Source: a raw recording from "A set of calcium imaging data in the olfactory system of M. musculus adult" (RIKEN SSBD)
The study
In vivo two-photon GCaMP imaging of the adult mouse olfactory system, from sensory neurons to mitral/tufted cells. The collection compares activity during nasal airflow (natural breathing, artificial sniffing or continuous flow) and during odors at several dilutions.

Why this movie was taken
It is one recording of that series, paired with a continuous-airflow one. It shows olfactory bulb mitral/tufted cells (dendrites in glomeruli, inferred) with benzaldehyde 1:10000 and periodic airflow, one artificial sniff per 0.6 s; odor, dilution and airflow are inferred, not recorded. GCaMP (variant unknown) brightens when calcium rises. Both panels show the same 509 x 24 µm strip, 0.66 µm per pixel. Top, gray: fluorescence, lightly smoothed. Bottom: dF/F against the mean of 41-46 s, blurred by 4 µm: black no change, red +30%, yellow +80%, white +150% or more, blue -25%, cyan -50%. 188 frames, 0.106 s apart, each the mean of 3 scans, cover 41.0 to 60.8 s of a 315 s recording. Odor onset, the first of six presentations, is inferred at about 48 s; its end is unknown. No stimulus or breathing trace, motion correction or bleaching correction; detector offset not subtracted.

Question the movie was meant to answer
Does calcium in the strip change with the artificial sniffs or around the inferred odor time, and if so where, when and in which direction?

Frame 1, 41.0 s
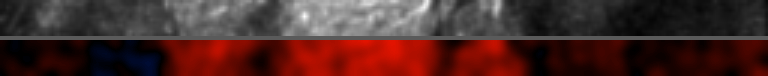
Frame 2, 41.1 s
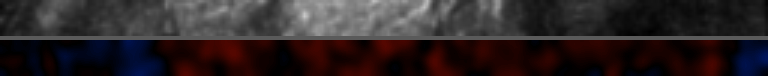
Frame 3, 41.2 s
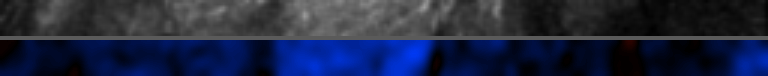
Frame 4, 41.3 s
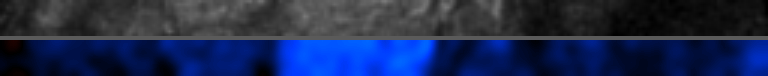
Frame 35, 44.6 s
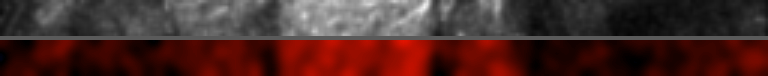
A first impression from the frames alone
Sniff-cycle timing differs between glomeruli: the outer flank lags and the far-end domain leads the middle glomerulus. Seen: when the middle glomerulus is rising or newly high (42.1, 43.2, 52.2, 54.8 s), the outer flank is often still below its mean. When the middle has fallen (45.4, 46.6, 47.1, 58.5 s), the outer flank is often above its mean. The sign changes sharply at its border with the preceding domain. The far-end domain does the reverse: it is already positive while the middle is low and rising (44.4, 48.0, 53.4 s) and already negative while the middle is falling (41.1, 48.3 s). The notes found that the outer flank also responds to odor about 0.1 s later. Inference: each glomerulus has its own sniff latency, shared by air-driven and odor-driven input. Possible causes are receptor position in the nose, receptor sensitivity, or a tufted versus mitral contribution. The outer flank swing is small (about 4-9%), so single frames are only suggestive.

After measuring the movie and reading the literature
Neighboring bulb patches peak at different sniff times
In one recording from one mouse, each puff of air drives a calcium wave in neighboring patches of the smell center, and one edge patch peaked earlier than the middle one in all 25 sniffs measured, while the late timing of the weakest patch holds on average but may not be its own.

What could not be tested comes first: there is no second periodic-airflow movie, no airflow trace, no axial-motion measure and no reference signal, and only about 20 s of 315 s. One test, on the margin beside the outer flank, came out against part of the claim.

Pulsed air excites the olfactory bulb even without odor. Every domain of this strip follows the 0.602 s cycle, which takes 94% of the middle domain's variance outside odor; the continuous-airflow movie has no such rhythm.

The domains are out of step. The far-end strip leads the middle glomerulus in 25 of 25 sniffs, by 35 ms [29,40]. The preceding domain leads in 19 of 25, by 16 ms [8,23]. The far odor-responsive field lags in 22 of 25, by 30 ms [20,40]; the right-hand domain does not differ. The outer flank lags by 48 ms [20,74] on average and in 11 of 11 two-sniff windows, but in only 17 of 25 single sniffs (p=0.11). Signs agree before and after odor.

Lateral motion, bleed from the middle glomerulus and low amplitude do not produce these lags. Averaging three scans per frame shifts phase by at most 0.5 ms in simulation.

The outer lag is the weak half. An odor-silent margin beside it lags by 71 ms and is later than the outer flank itself in 19 of 25 sniffs; a gap between domains lags by 32 ms. With the margin's fractional signal removed from both traces the outer lag is 36 ms [-18,94]; in raw units it is 43 ms [5,82]. The far field's lag falls to 10 ms [-15,31] in raw units. The far-end and preceding leads survive both corrections, though the far-end strip is some ten columns wide, at the image edge, and indicator kinetics may contribute.

The proposed shared latency for air and odor is not established. The outer flank is last to odor in 2 of 2 movies, as proposed. But the far field is later than the right-hand domain in 21 of 25 plain sniffs and earlier at odor onset in 2 of 2 movies. The domains with the clearest leads have no comparable odor rise.

Seen: timing differences between image domains in one movie. Inferred: that these are glomeruli. Untested: receptor position, sensitivity, mitral or tufted origin. The nearest paper I opened, PMC7378796, already reports varied sniff phases in bulb glomeruli and output neurons; glomerulus-specific odor latency is in PMC6397951. The likely source paper, unopened, is titled mechanosensory-based phase coding. The differences are expected, and little is new beyond this strip's values.

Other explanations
1. Shared weak late background (neuropil, out-of-focus light, blood flow) sets the outer flank's phase: about 45% as the main cause of the OUTER lag. For: margin and column-145 gap lag; dF/F subtraction leaves an interval including zero. Against: raw subtraction keeps +43 ms; gap at column 88 does not lag; bright and dim outer pixels lag equally, 47-49 ms. It does not explain the far-end or preceding lead, which survive both subtractions.
2. Indicator kinetics or nonlinearity: about 25% as a substantial contributor. For: the earliest wave is also the largest and falls fastest. Against: rise and trough are early too.
3. Bleed from the middle glomerulus: under 5%; removing 2-8% lengthens the outer lag to 59-130 ms.
4. Motion: lateral, under 5% (0.012 and 0.004 px at the sniff frequency; lags unchanged). Axial motion unmeasured, about 10%.
5. Averaging, sampling or excerpting: under 3%. Simulated three-scan averaging shifts phase by at most 0.5 ms; all columns share frame times; the excerpt cannot create a lag but may not represent the 315 s.

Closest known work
Nearest opened: PMC7378796. Same: sniff-locked GCaMP6f activity without added odor is measured per unit, in 359 OSN glomeruli and in mitral and tufted cells, with phase distributions and tufted/mitral difference. Differs: natural breathing, not artificial airflow; M/T somata, not glomerular dendrites.
PMC6397951 (opened): glomerulus-specific odor latency over about 150 ms in juxtaglomerular cells; differs in cell type and odor.
PMC6597857 (opened): artificial inhalation, glomerulus- and odor-specific input latency; differs in 0.25 Hz inhalation with odor.
PMC13116878 (opened): airflow shapes glomerular basal activity; no cycle timing.
Iwata et al. 2017: not opened.
Left as new: only the values for this strip and the unreplicated far-field order change.

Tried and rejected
Rejected: lateral motion, bleed from the middle glomerulus, saturation (none before odor), strobing and low-amplitude bias, three-scan averaging. Not rejected: shared late background for the outer flank, indicator kinetics, axial motion. Went against the claim: margin and column-145 lag, outer lag in only 17 of 25 single sniffs, far/right-hand order change with odor. Searches did not find the source paper; PMC10904487 had no match.

